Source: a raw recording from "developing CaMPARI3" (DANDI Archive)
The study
CaMPARI is a fluorescent calcium sensor that violet light converts permanently from green to red while calcium is high. It also dims reversibly on binding calcium, the opposite sign to GCaMP. The authors expressed CaMPARI1 and candidate variants in mice with viral vectors and compared them by two-photon imaging of living visual cortex.

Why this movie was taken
It is one of many recordings made to compare variants. This P60 mouse received variant 9 by retro-orbital injection of a PHP.N-capsid virus. Two-photon imaging at 950 nm, 160 um deep by the recording's name, during visual stimulation (type and timing not stored). Left: fluorescence (active neurons should darken). Right: same area, fall below each pixel's 85th percentile in the clip, in noise units, 1 (black) to 10 (white). Faint flickering mottle is noise; movement, bleaching, stray light or vessel shadows can also show. No motion or bleaching correction. The clip runs 0 to 59.6 s, 150 frames about 0.4 s apart, each averaging 12 raw frames, smoothed in space and time. It is a 172x172 px crop of a 512x512 field, enlarged 2-fold; crop and excerpt were placed using the authors' traces, so not a random sample. Scale not recorded; orientation may be rotated or mirrored.

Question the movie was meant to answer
Does this variant's fluorescence change during visual stimulation in living cortex, and if so where, when and by how much?

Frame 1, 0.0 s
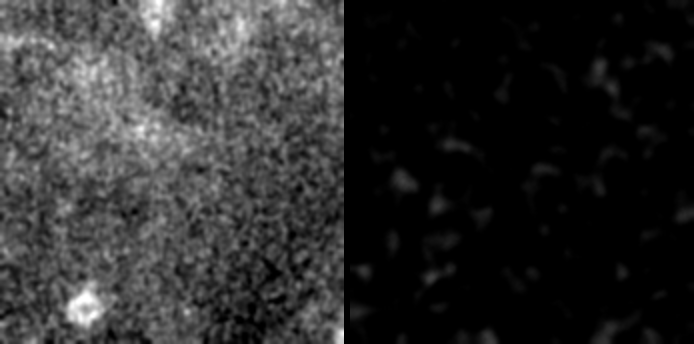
The tissue is layer 2/3 of visual cortex, judging by the 160 µm depth, where excitatory and inhibitory neurons lie in a dense neuropil of dendrites, axons and glia. A blood-borne PHP.N virus has delivered CaMPARI variant 9 to some of these cells. When a neuron fires, voltage-gated channels admit calcium, which binds the sensor's calmodulin; the calmodulin then grips its partner peptide and dims the fluorescent protein until pumps and exchangers clear the calcium. A visually driven neuron should therefore darken for as long as its spiking keeps calcium high, and the experiment asks whether this variant does so in the living brain.

At the start, one neuron stands out, its soma a bright ring around a darker centre, as expected if the sensor fills the cytoplasm and is largely kept out of the nucleus. A second bright structure is cut by the field edge, and a thin bright strand nearby is probably a neurite. Elsewhere the hazy signal probably comes from fine processes and out-of-focus cells. The fall map holds only faint scattered patches, none filling the ring-shaped soma, so no cell shows a convincing calcium rise yet. The bright soma is probably near resting calcium, although brightness also depends on how much sensor it makes.

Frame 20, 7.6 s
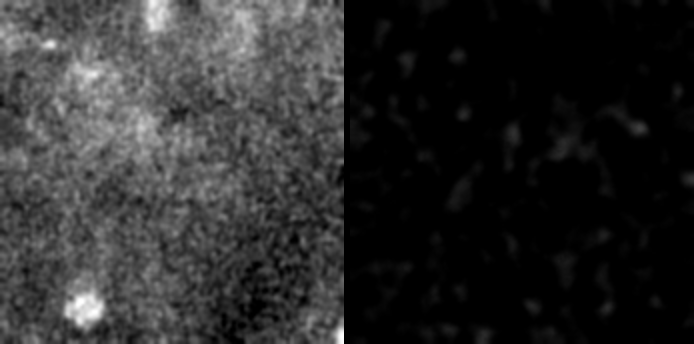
No neuron shows a sustained calcium rise over these 7.6 s. The bright soma near the lower edge holds its brightness throughout, and the fall map never fills its outline, so its sensor probably stays mostly calcium-free. That fits a cell that is silent or firing too sparsely for this variant to report. It may simply not prefer the current stimulus, or no stimulus may be on, since the timing is unknown. Its dark nuclear centre looks less distinct now, but it came and went in between, which suggests noise or a slight focus shift rather than sensor entering the nucleus.

The neuropil is just as steady: its faint map patches change place from moment to moment, without the persistence expected of calcium in a fixed process. The thin strand keeps a small bright spot, possibly an axonal swelling or a process crossing the focal plane. A small dark gap beside the central haze persists, probably an unlabelled cell or a vessel rather than an active neuron.

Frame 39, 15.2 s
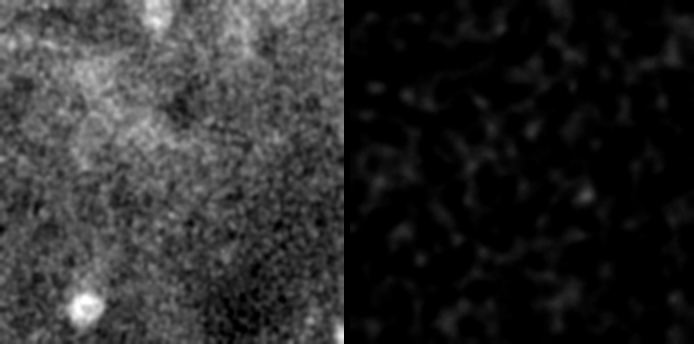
The bright neuron dims slightly and briefly, but not enough to establish a calcium rise. Its cytoplasmic rim loses about a tenth of its brightness above the surroundings around 12.8-14.4 s. A little spiking could dim the sensor this much. However, the cell brightened by nearly as much at about 6 s, and the fall map marks its soma only faintly, so photon noise explains the dip equally well. Brief or sparse spiking could be hidden in the same noise.

From about 14.4 s faint falls spread through the neuropil, including around the central haze. Shared synaptic input could raise calcium in many fine processes at once, but here the dim neuropil darkens by about as much as the bright haze, roughly 1% of the recorded signal. Calcium should dim strongly labelled structures most, so a change in background light or detection fits better. The bright spot on the thin strand fades, returns and is weak again, and a faint ring, possibly a weakly labelled soma, emerges in the haze; both are small enough to be noise. Persistence in the same places would favour calcium.

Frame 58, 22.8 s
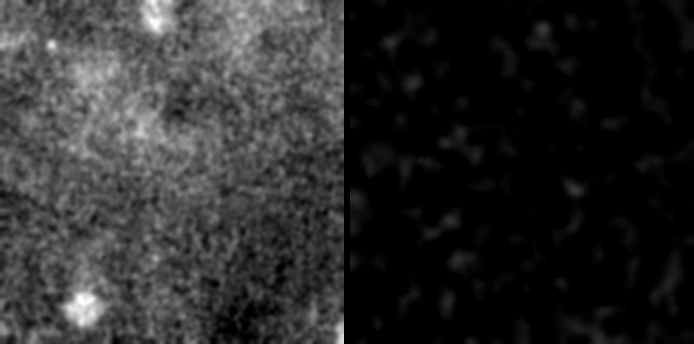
The bright neuron shows a brief fall at its centre, not the cytoplasmic dimming expected of a calcium rise. At 20.0-20.4 s the nuclear region darkens and a compact fall covers it, while the surrounding rim changes little, and the centre recovers by 21.2 s. Calcium should dim the sensor-rich cytoplasm at least as much as the nucleus. The centre also fills in and clears at other moments, so photon noise in a small area is the likeliest cause.

The same neuron shows a faint halo on the side facing the central haze, and at times a short stub or thin strand there. This is probably a proximal dendrite lying partly out of the focal plane. Its intermittent visibility does not show growth or activity.

The widespread neuropil falls seen at 15.2 s continue to about 19 s without settling in fixed places, then become sparse by 20.4 s, which weakens the case for shared synaptic calcium. The bright spot on the thin strand returns, dips briefly near 19.2 s and recovers. Another faint ring, possibly a weakly labelled soma, appears briefly near the far edge, and noise could produce it.

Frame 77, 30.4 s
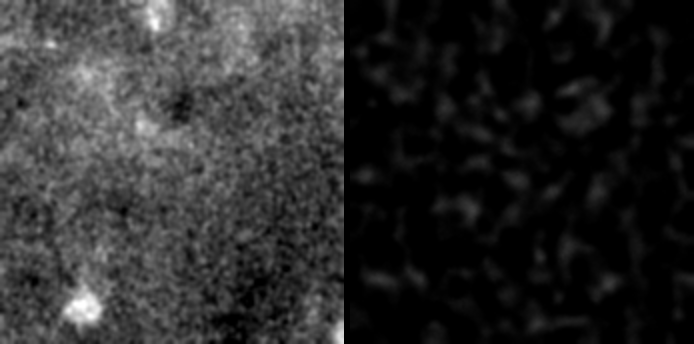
The labelled neuron goes through another interval without a detectable calcium rise: its soma stays bright and the fall map never fills its outline. After more than 30 s this points to a cell that is quiet, or firing too little for this variant to report. The stub facing the central haze is visible again at the end, in the same place as before, which strengthens its reading as a proximal dendrite.

The one new candidate for activity is a compact, roughly soma-sized fall in the neuropil just beyond the dark gap, on the side away from the central haze. It builds from 29.6 s, peaks at about 30.0 s and is still present at 30.4 s, so it is not a single-frame flicker. It could be calcium dimming the sensor in a weakly labelled or out-of-focus cell. However, no cell body is visible there and the fall is weak, while patches of neuropil elsewhere brighten by as much in this clip. Noise is therefore at least as likely, and persistence or recurrence there would be needed to support a calcium response.

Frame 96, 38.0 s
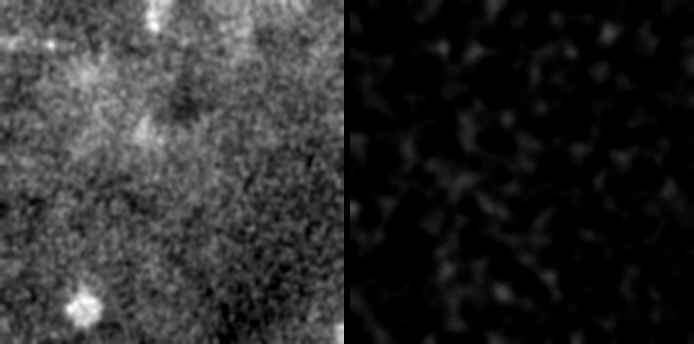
The candidate calcium response beyond the dark gap does not hold up: the soma-sized fall is gone by 31.2 s and does not return in this interval. In all it lasts little more than 1 s. A brief calcium transient in a hidden cell could be that short, but with no visible cell body and no recurrence, noise is the better explanation. A similar compact fall within the central haze builds from 33.6 s, peaks at 34.4 s and is gone by 35.2 s, so it deserves the same caution.

The labelled neuron carries a faint fall over most of its soma at 32.8-33.6 s. Its nuclear centre darkens then, while its cytoplasmic rim dims by only a few per cent, and both recover by about 34.4 s. Calcium should dim the rim at least as clearly, so this is not a convincing rise. The thin strand's bright spot weakens around 34-37 s, then is distinct again at 38.0 s. Calcium could dim a swelling reversibly, but only a weak fall marks the spot at 36.8 s, and noise could produce it.

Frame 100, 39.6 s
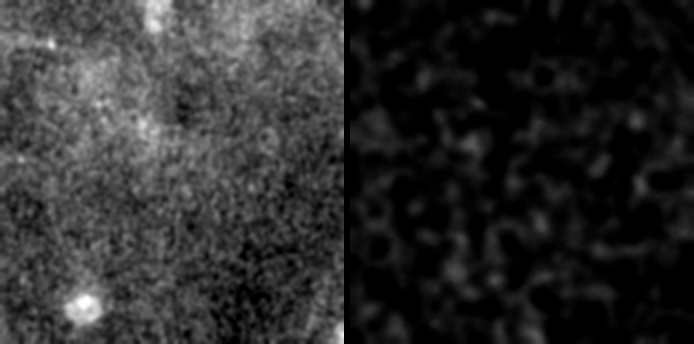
The whole field dims here, but the pattern does not fit calcium in labelled cells. From about 38.4 s weak falls spread widely, as the recorded signal drops by roughly 1.5% and by about the same amount in bright haze and dim neuropil. Calcium should dim sensor-rich structures most, so a change in background light or detection is likelier.

The labelled neuron brightens briefly at 38.4-38.8 s, by about a tenth of its brightness above the surroundings, then returns to its usual level by 39.6-40.0 s. Since a calcium rise only dims this sensor, that rise is a useful measure of how far the soma can vary without activity. The stub facing the haze is less visible and the strand leading to the bright spot looks more continuous, but none of the visible structures changes beyond noise together, so these details give no good evidence of tissue movement.

One compact fall beside the central haze builds from 38.4 s and peaks at about 39.2 s. It outlines no cell, and its start coincides with the field-wide dimming, so calcium in a hidden process remains only a weak possibility.

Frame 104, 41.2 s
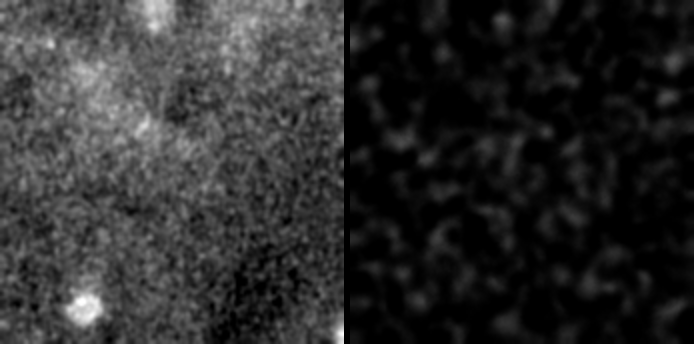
The field stays dim through this interval, with widespread weak falls and no convincing calcium response. The labelled soma remains bright and near its usual level above the surroundings, and the faint halo where its probable proximal dendrite lies is visible again. The strand and its bright spot look weaker by 41.2 s. This could be a slight change in focus, but it is not matched by the soma and is small enough to be noise.

The compact fall beside the central haze fades gradually from 40.0 s rather than ending abruptly, and by 41.2 s it is only a weak patch among many. It has lasted close to 3 s, longer than temporal smoothing alone would produce. Calcium in a hidden process could look like this. Still, the fall outlines no cell and sits within a field that is dimmer everywhere, which prolongs any local dip on the map, so noise added to the field-wide dimming remains likelier.

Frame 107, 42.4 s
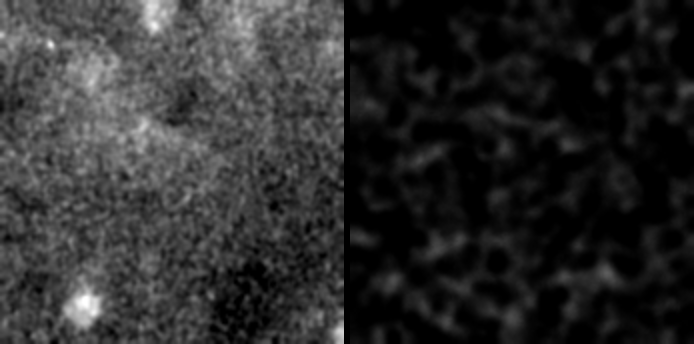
The labelled neuron shows a weak fall that follows its cytoplasmic rim, though it is too small to count as a calcium response. By 42.0-42.4 s most of the rim carries a faint ring-shaped fall with the nuclear centre relatively spared, and the rim has lost close to a tenth of its brightness above the surroundings since 41.2 s. The centre therefore looks less distinct because the rim around it dims. Calcium in the cytoplasm would give this pattern. However, the cell brightened by as much at 38.8 s, and the map is raised across the whole field, so noise is at least as likely.

In the neuropil, two weak falls last longer than most of the flicker. One is a short, slanted streak between the central haze and the labelled neuron, clear from 41.6 to 42.4 s. The other is a patch closer to that neuron, beyond its halo, which changes shape throughout the interval. Calcium in a stretch of dendrite or axon could dim the sensor in such a streak, but no matching process is visible in the fluorescence, and temporal smoothing can carry noise across these few frames. The thin strand's bright spot sharpens again, which noise explains readily.

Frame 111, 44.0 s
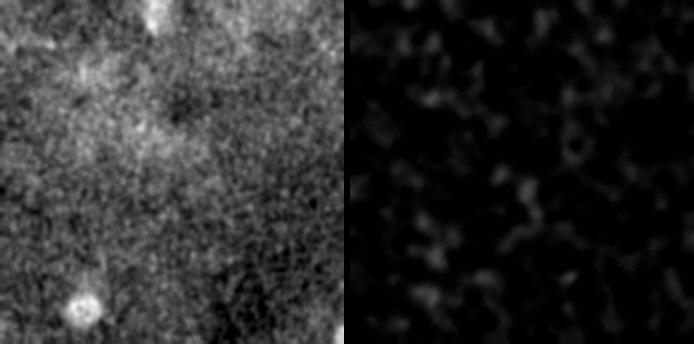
The labelled neuron keeps a weak fall over most of its soma, without a convincing calcium rise. The ring-shaped fall on its rim is still present at 42.8 s, then spreads over the centre from 43.2 s, where the nuclear region darkens as well. The rim does not dim further and stays close to a tenth below its level at 41.2 s. Cytoplasmic calcium could begin this way, but the change is within the range by which this soma also brightens. The re-emerging dark nucleus is therefore no sign of activity, and the probable proximal dendrite is faintly visible again by 44.0 s.

The field brightens again from about 42.8 s, and the falls in surrounding neuropil thin out. The slanted streak is gone by 43.2 s, which weakens its case as a calcium signal in a process. The patch beyond the neuron's halo persists to 44.0 s but keeps changing shape, unlike a fixed dendrite. A curved, thread-like fall now appears between the central haze and the dim far region, but it assembles from shifting pieces only over 43.6-44.0 s and matches no process in the fluorescence, so smoothed noise is likelier than dendritic calcium. At the same time the strand's bright spot starts to dim, with a weak fall over it.

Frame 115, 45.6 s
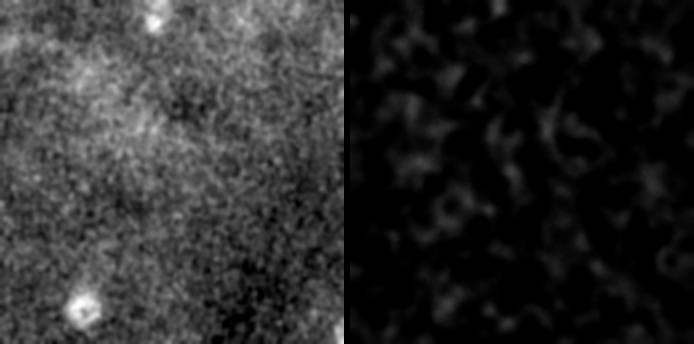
The strand's bright swelling is the main structure to change: it dims by about half relative to its surroundings by 44.8-45.6 s. A weak fall overlies it, while the strand itself stays nearly constant. Calcium entering an axonal swelling could dim the sensor there. However, the fine bright points in the central haze also weaken by 45.6 s, and background spots of this size sometimes dip as deeply, so noise or a slight focus change remains likely. The edge-cut process looks rounder at its inner end, but that change is well within noise.

The labelled soma keeps a bright rim, and the weak fall over it persists mainly on the dendrite side, with no further loss of brightness. This gives no clear sign of raised calcium.

The curved, thread-like fall breaks up by 44.8 s, which counts against dendritic calcium. A short streak remains nearby to 45.6 s, but it shifts and shrinks. A ring-shaped fall between haze and neuron at 45.6 s resembles a soma's cytoplasm, yet no cell is visible there, and similar small rings come and go elsewhere, so it is probably smoothed noise.

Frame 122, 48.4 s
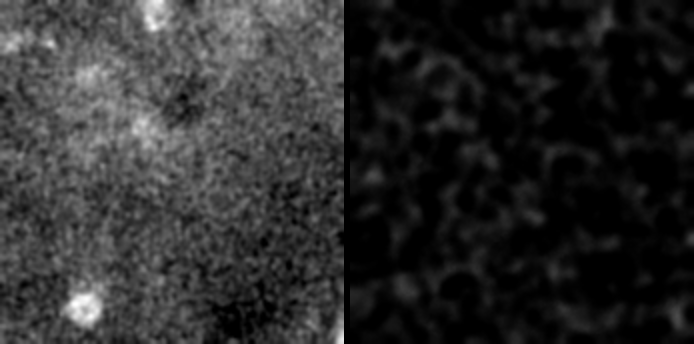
The labelled neuron shows its best candidate so far for a whole-cell calcium rise. A fall strengthens over its soma from 46.0 s, covers about three quarters of it at 46.4-46.8 s and extends into the cone where the proximal dendrite leaves. The cytoplasmic rim dims by close to a tenth of its brightness above the surroundings, then recovers by 48.4 s. This is the shape expected when spiking admits calcium to the soma and dendrite base, and it stands out from neighbouring neuropil more than before. But the soma brightened by as much at 38.8 s, so the dip may still be noise. It is also short: in another neuron of this mouse, the same variant dimmed far more and took about 8 s to recover halfway.

The strand's swelling stays dim to about 48 s under a weak fall, then brightens by 48.4 s. At about 5 s, this dip is the longest there so far, yet a single one cannot separate bouton calcium from noise or focus.

In the neuropil, the soma-like ring breaks up by 46.4 s, supporting noise. A new ring forms in the haze from 47.2 s and widens into an arc, and a compact fall below the haze stays fixed from 47.2 to 48.0 s, then weakens; neither outlines a visible cell.

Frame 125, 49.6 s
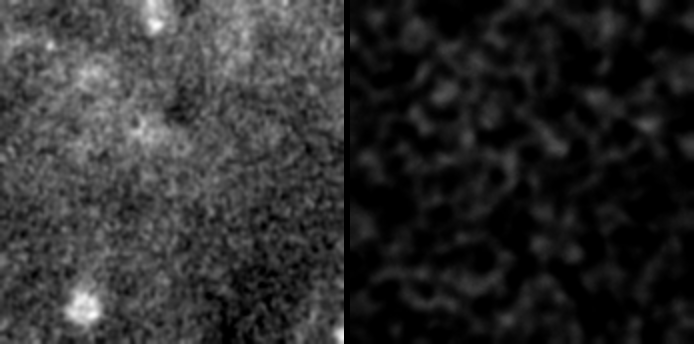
The whole field dims slightly again, and the labelled neuron shows no convincing calcium rise. The falls that spread through the neuropil by 49.6 s come with a drop of about 1% in the recorded signal, in dim as well as bright tissue, which points to background light or detection more than to synaptic calcium. The soma's rim keeps the brightness it had regained by 48.4 s. A weak, curved fall reaches its dendrite side by 49.6 s, but it is part of a longer, looping band running into neuropil on both sides. Calcium in this cell should instead dim the whole cytoplasm.

In the neuropil, the arc around the bright point in the haze breaks up from 48.8 s. A compact fall between the haze and the dim far region peaks at 48.8 s, then fades without outlining a cell. A thin, straight fall beyond the dark gap holds its place from about 48.4 to 49.2 s, then fragments; a dendrite is possible, but no matching process is visible and smoothed noise could last that long.

The edge-cut process and the strand change in outline only within noise, so they give no evidence of a focus shift.

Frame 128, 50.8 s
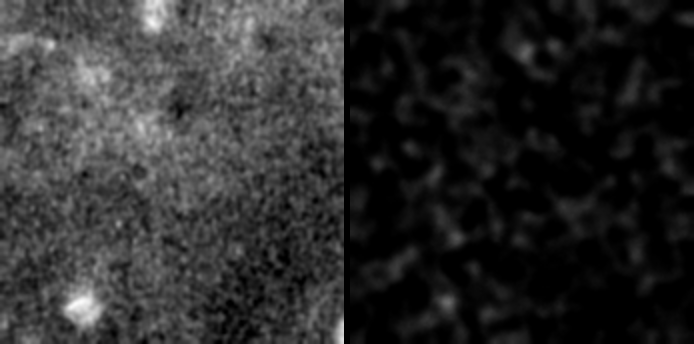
The labelled neuron dims slightly, most clearly on one side of its soma. From about 50.0 s a compact patch of fall sits there and strengthens to 50.8 s, by which time a weaker fall covers most of the soma. Its cytoplasmic rim loses about a tenth of its brightness above the surroundings, while a bright bar crosses the usually darker nucleus. Calcium entering the cell could dim the rim, and a local start on one side is possible. However, calcium would not brighten the nuclear region, and swings of this size occur in both directions in this soma, so noise is at least as likely. The looping band that touched this cell at 49.6 s has broken up.

The strand becomes a little more continuous up to its bright spot, and the bright arc in the haze blurs. Both changes are small enough to be noise, and the soma does not visibly move, so they are poor evidence for a focus shift.

In the neuropil, a roughly soma-sized ring of fall forms between the dark gap and the edge-cut process at 50.4-50.8 s. No matching cell is visible, so noise remains likelier than calcium.

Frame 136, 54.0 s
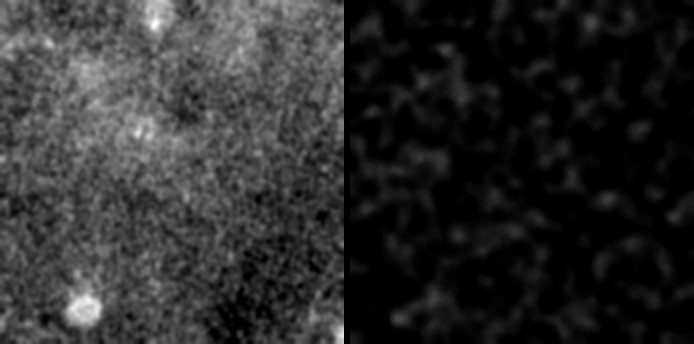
The labelled neuron stays slightly dim for about 3 s, which makes this a candidate, though a weak one, for raised calcium. Its cytoplasmic rim remains close to a tenth below its 50.0 s brightness through 54.0 s. The strong patch on one side persists to about 51.6 s and then weakens, but a fainter fall remains over most of the soma and strengthens again as a band on the dendrite side at 53.6 s, when it covers nearly the whole cell. Modest spiking could hold cytoplasmic calcium up for this long. A gradual loss of sensor brightness, as in bleaching, also raises the fall map most steadily over a bright cell, and photon noise adds swings of this size, so the change cannot be assigned to activity.

In the neuropil, two compact falls near the field edge, beyond the central haze, hold their places from 52.0 to 52.4 s. One remains compact at 52.8 s, and both are gone by 53.6 s. Another beside the haze's bright points peaks at 52.8 s and also disappears. Brief calcium rises in hidden processes are possible, but no cell is visible at any of these sites. The soma-like ring noted at 50.8 s has gone, and a larger arc at 54.0 s lies in the dimmest neuropil, so noise is likelier for both.

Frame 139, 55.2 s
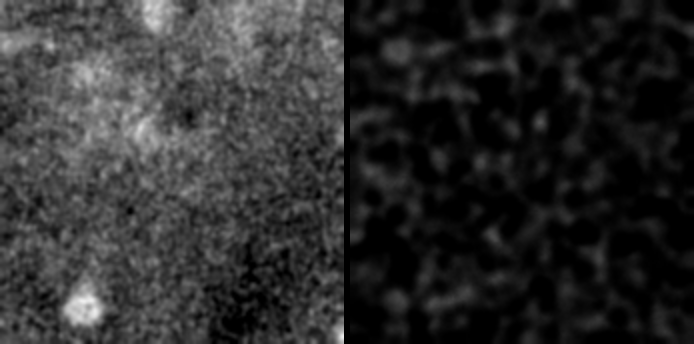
The strand's bright swelling gives another candidate for calcium, because this fall lies on a visible structure. A compact fall appears there by 54.4 s, strengthens at 54.8 s and covers the spot at 54.8-55.2 s, while the swelling dims. Calcium entering an axonal swelling could dim the sensor this way. The same spot dimmed for longer, also with a weak fall over it, from about 43 to 48 s. That repeat keeps a bouton signal possible, but photon noise in so small a spot is comparable, and no stimulus time ties the two together.

The labelled neuron's rim has brightened again since 54.0 s, which ends its 3 s of slight dimming. A weak fall still covers most of the soma by 55.2 s, strongest over the centre, but it merges with falls in the surrounding neuropil, so it is not a distinct cellular response. The probable proximal dendrite shows as a tapering cone.

Weak falls spread across the field from 54.8 s as the recorded signal drops in bright and dim tissue alike, which fits background light or detection better than widespread synaptic calcium. The large arc in dim neuropil has broken up, supporting noise.

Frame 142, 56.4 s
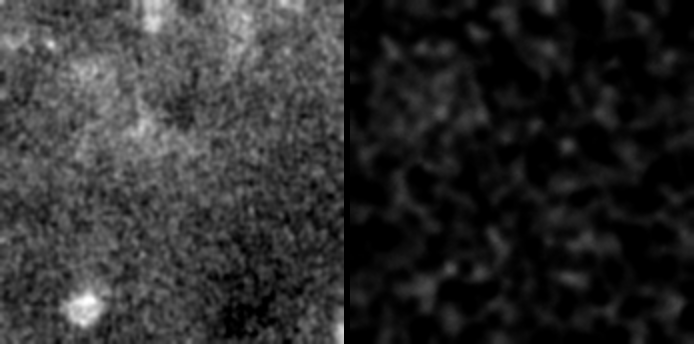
The strand's swelling recovers quickly, so its candidate calcium rise is either very brief or not calcium at all. The fall over it weakens by 55.6 s and is an off-centre sliver by 56.0-56.4 s, while the swelling sharpens and brightens again. Pumps and exchangers clearing calcium from an axonal swelling could restore the sensor's brightness. But the sensor must also release its calcium, and CaMPARI1, the parent of this variant, unbinds calcium slowly [PMC6202339]. Recovery within about 1 s therefore fits noise, or a small drift in focus, at least as well.

The labelled neuron's probable dendrite fades by 56.0 s and its nuclear centre fills in by 56.4 s. A weak fall still covers most of the soma to 56.0 s, then thins, but falls in the surrounding neuropil are nearly as strong and the rim holds its brightness. This gives no clear sign of whole-cell calcium.

In the central haze, a compact fall grows from 55.6 to 56.0 s, then gives way to a broader, weak fall by 56.4 s, as the haze dims slightly. Shared calcium in fine processes is possible, but the field is dimming in bright and dim tissue alike, so background light or noise is at least as likely unless the fall persists.

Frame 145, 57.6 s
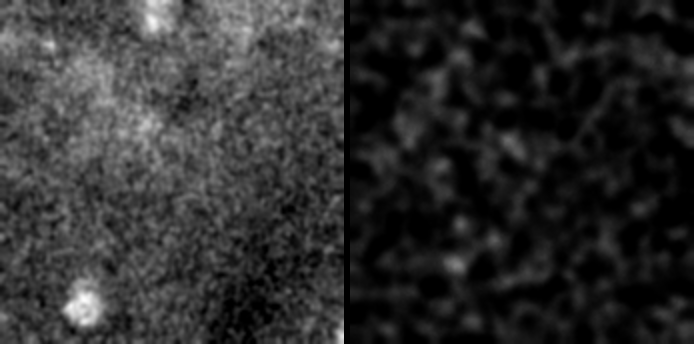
The labelled neuron's surroundings give a brief candidate for dendritic calcium, but its soma shows no whole-cell rise. A compact fall just beyond the soma, slightly to one side of its probable proximal dendrite, starts as a small spot at 56.4 s, is strongest at 57.2 s and weakens by 57.6 s. It is the strongest local fall on the map so far. Calcium entering an out-of-focus stretch of dendrite could dim the sensor there. However, the fall misses the visible stub, which becomes clearer as a small knob by 57.6 s, and the soma's rim is, if anything, slightly brighter than at 56.0 s. Other patches of neuropil have brightened by as much in this clip, so noise is likelier than a dendritic signal without recurrence.

The edge-cut process and the strand's swelling vary only within noise, so there is no good evidence that the tissue moved.

The haze's broad fall breaks into separate patches by 57.2 s, arguing against sustained shared calcium. A thread-like fall beyond the dark gap appears only at 57.6 s and matches no visible process.

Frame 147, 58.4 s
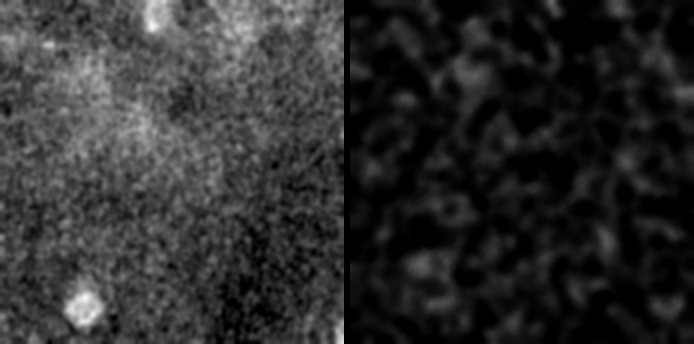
The labelled neuron regains a weak fall over its soma, but still shows no convincing calcium rise, and the candidate dendritic signal beside it loses support. The fall just beyond its soma splits into two weak patches at 58.0 s, and by 58.4 s the stronger one lies on the opposite side of the probable proximal dendrite. Calcium in a fixed process should fade in place rather than cross to the other side, so noise is likelier. The dendrite's knob also fades by 58.4 s.

A bar of fall crosses the centre of the soma, within a fainter fall covering about nine tenths of the cell. Whole-cell calcium could produce that coverage. But the cytoplasmic rim dims by only a few per cent from 57.6 s, and the neuropil around the cell carries falls nearly as strong, because the whole field is dimmer than at the start. This is therefore not a response of this neuron alone.

In the neuropil, the thread-like fall beyond the dark gap lasts, bent, to 58.0 s and breaks up by 58.4 s. A compact fall at the haze's edge fades with it. A small ring of fall forms between haze and neuron, where no cell is visible. None of these sites shows convincing activity.

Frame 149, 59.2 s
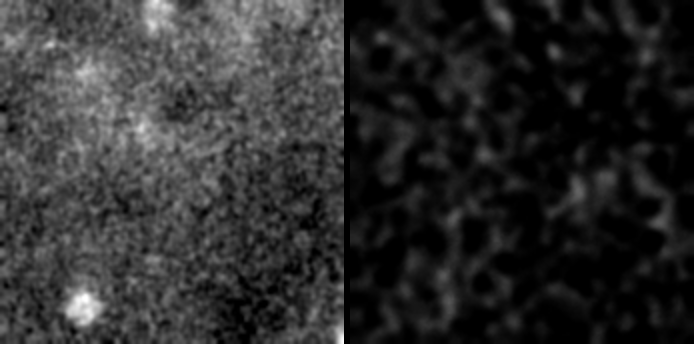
The labelled neuron carries a faint fall over its whole soma for a moment, but not as a clear calcium response. At 58.8 s the fall covers the full outline, and by 59.2 s it has shifted to the rim as the nuclear centre fills in brightly. The rim itself is several per cent dimmer than at 58.4 s. Cytoplasmic calcium would dim the rim first, yet the neuropil around the cell shows comparable falls, the change is within this soma's usual swings, and the whole clip has been slowly dimming, so noise on top of bleaching is likelier. The bright points in the haze look sharper, which is also within noise.

In the dim neuropil beyond the haze, two neighbouring falls strengthen from 58.4 to 59.2 s, and separate pieces nearer the field edge join into a curved band. Hidden processes could be taking up calcium, but none is visible there and noise could sustain falls of this strength.

Across nearly a minute, this area shows no clear response. The soma has lost roughly a tenth of its brightness above the surroundings, in proportion with other labelled tissue, as bleaching would produce.

